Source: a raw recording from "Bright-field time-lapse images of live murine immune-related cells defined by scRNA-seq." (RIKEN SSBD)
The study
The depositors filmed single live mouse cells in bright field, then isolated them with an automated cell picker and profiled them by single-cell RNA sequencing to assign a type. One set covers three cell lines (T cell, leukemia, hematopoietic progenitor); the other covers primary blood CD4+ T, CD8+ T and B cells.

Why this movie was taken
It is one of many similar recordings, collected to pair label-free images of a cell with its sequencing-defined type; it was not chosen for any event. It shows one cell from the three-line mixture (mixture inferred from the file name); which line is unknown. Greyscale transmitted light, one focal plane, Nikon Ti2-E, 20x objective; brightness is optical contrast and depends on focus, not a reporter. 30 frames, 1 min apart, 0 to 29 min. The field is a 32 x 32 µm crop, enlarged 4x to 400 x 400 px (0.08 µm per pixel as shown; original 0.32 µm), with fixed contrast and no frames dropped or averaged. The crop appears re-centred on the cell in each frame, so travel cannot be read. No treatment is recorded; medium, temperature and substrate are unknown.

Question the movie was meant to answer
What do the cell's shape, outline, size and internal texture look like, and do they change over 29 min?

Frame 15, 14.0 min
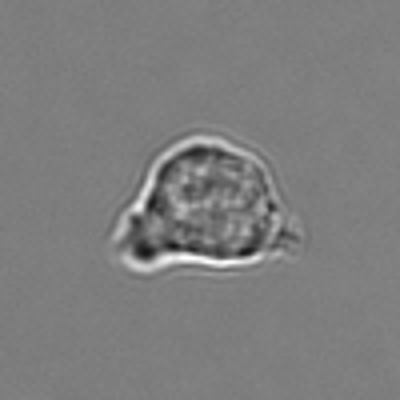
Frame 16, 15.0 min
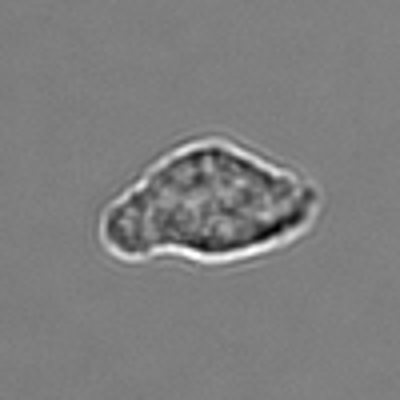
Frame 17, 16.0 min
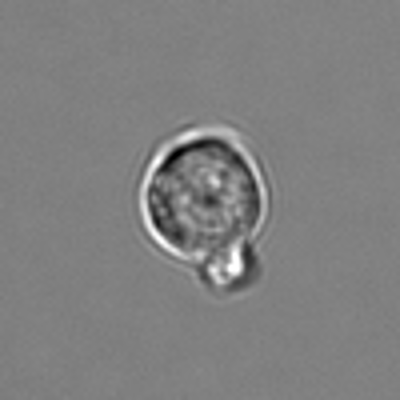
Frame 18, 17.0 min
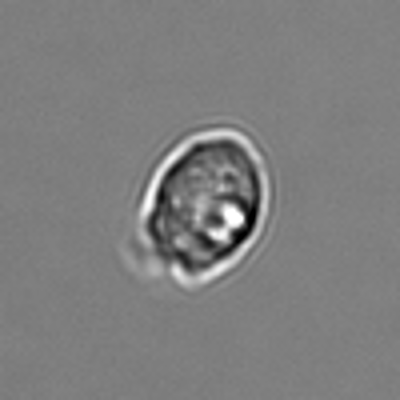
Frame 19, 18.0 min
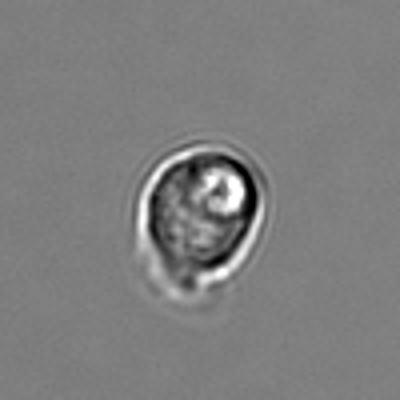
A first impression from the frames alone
Travel, lobe contrast and lobe steadiness all change together at about 15-17 min, as if the cell gained a foothold and lifted its rear. Frames: up to 15 min the knob is dark with a bright edge and swings widely around the body (by my estimate from the sheets, more than 100° between 5 and 15 min). From 16 min the projecting lobe is bright with a dark surround, and from 20 min it stays on one side within roughly 50° by eye. Notes: in the same minutes, large jumps on one course end and slow travel in the opposite sense begins. Established: lymphocyte uropods can be raised off the substrate. Inference: a loosely held, drifting cell may have engaged the substrate at about 16 min, which fixed its rear, lifted it to the other side of the focal plane and let it crawl. The notes record these changes separately; their coincidence points to one attachment-triggered switch. This is a single cell and a single switch, and a plate-wide focus or flow change could produce some of it.

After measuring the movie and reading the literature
Drifting immune cell turns back, its lobe inverts
In one of six filmed cells, fast and nearly straight stop-and-go travel turned into slow travel the other way, and within about a minute its projecting lobe changed from dark to bright, suggesting a change of height; whether the cell gripped the surface was not tested.

What could not be tested comes first: the files contain no contact image, no z-stack, no neighbouring cells and no flow record, so a foothold cannot be demonstrated. The sequence was seen in one of six movies.

The movie shows one mouse immune-type cell of unknown line in a re-centred crop. Faint background texture still reveals its path, with match scores above unrelated backgrounds; the fastest early steps are less secure because often only one half of the background supports them. From 3 to 16 min the cell went 185 um along one direction at a mean 15 um per minute. It then turned by about 160 degrees and covered 34 um in 13 min at about 4 um per minute.

Within a minute of the turn, its projecting lobe inverted contrast: bright outer edge in 11 of 11 frames at 5-15 min, dark in 11 of 11 scored frames from 16 min. Rim means show no step, and most of the remaining outline stays bright-edged, though about half of it was dark at 4, 11 and 12 min. A whole-cell focus shift is therefore unlikely. A bright disc over the body at 17-18 min fits a lobe above or below it. A dark left pole and a bright right lobe coexist at 20 and 22 min, so this may be a new lobe, not the old knob tipping.

The third claimed change fails: the knob was as steady at 8-15 min as at 20-29 min, about 54 against 53 degrees.

Nor does stopping require inversion. This cell nearly stopped at 5-8 min with its lobe uninverted. A progenitor cell had one pause with an inverted lobe and one without: 2 of 4 slow episodes in the two cells. Its inversion was brief and brought no reversal. It also travelled in almost the same direction as this cell, which keeps passive drift alive. Three other cells stayed in place and one wandered.

The best reading is a re-orientation, with the trailing lobe out of the focal plane. Attachment as its trigger is possible but untested. Raised, detached uropods and two opposed attachment states are known from lymphocytes under flow (PMC10651737; also). What is left as new is one time course in one cell, without measured adhesion or flow. No source paper was found.

Enlargement or display contrast cannot produce the inversion, but one-minute sampling can make separate changes look simultaneous.

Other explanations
(1) Passive drift or flow that stopped or reversed at 16 min. For: net/path about 0.95 at up to 31 um/min, and a progenitor on another plate travels along nearly the same direction (-25 against -32 deg), i.e. both strongly directional cells. Against: the leukemia cell wanders and three cells stay in place, but they may have been filmed at other times. Neighbours not visible, so untested. About 40% that drift contributed; compatible with re-orientation.
(2) Active crawling throughout with spontaneous polarity reversal, no adhesion change. For: coexisting poles at 20 and 22 min; an earlier stop. Against: fourfold fall in mean speed. About 35%.
(3) Focus change. Against: rim means unchanged and most of the outline keeps its sign. For: parts of the outline are dark-edged in some frames before the switch. About 5%.
(4) Stage or registration error. Against: cells that stay put jitter about 0.7-1.4 um per minute; steps from 12 min on agree in both halves. The fastest early steps are less secure. About 7%.
(5) Jump of the tracker to another cell. Against: the 15-16 min shift is 8.7 um, so both cells would be in view; one is. About 3%. Not checked for 0-3 min.
(6) Chance coincidence of two independent changes in one cell: a single event gives no test; cannot be excluded.

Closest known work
Nearest: PMC10651737 (opened, passages), review: T cells on ICAM-1 have an adherent front and a detached uropod extending upward; front-attached cells migrate upstream, rear-attached cells downstream. It cites Valignat 2014 and Hornung 2020, which I did not open. Same: raised trailing lobe, two opposed travel modes. Different: applied flow, known ligands, contact observed. Left as new: only the time course of a reversal and lobe inversion within one unperfused-looking, untreated cell of unknown line; adhesion unmeasured.
PMC8058417 (opened, passages): uropods often detached on ICAM-1; two states restated; swimming without adhesion. Human T cells, known ligands, applied flow.
PMC13741953 (opened, passages): KG-1a stem-cell line; upstream cells with bulbous uropods, downstream ones attached mainly at the uropod. Flow and gene deletions.
PMC8880896 (opened, passages): model of floating, stepping and pivoting lymphocytes. Its floating cells move little, opposite to the idea that loosely held means fast, unless something carries the cell.
PMC3428288 (opened, passages): migrating T cells, baseline 4.3 um/min, close to the late speed here.

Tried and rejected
Rejected: lobe steadiness as a third synchronous change; whole-cell focus measures, no step; one foothold as trigger of everything, because stopping and inversion separate in 2 of 4 slow episodes.
Failed or unused: first registration with too short a range failed on fast steps; steps 0-3 min unlinked; this cell could not be placed in the shared sensor map, so neighbours and position are untestable; deep-bright and dark-edge pixel counts were not specific to lobes, being as high in some other cells.
Against the reading in the progenitor movie: 2 of 13 frames with a detected main lobe are inverted (strong at 6 min, weak at 22 min); the one at 22 min precedes its fastest step, 15.2 um, not a stop.
Not run: blind or fully automatic lobe scoring; 17, 18 and 24 min unscored.
Could the file format cause it? Enlargement and fixed contrast cannot flip an edge's sign or create travel. Re-centring hides neighbours and true travel, which had to be reconstructed. One-minute sampling could hide intermediate lobe positions and make two changes look simultaneous. One focal plane leaves the sign of height unknown.

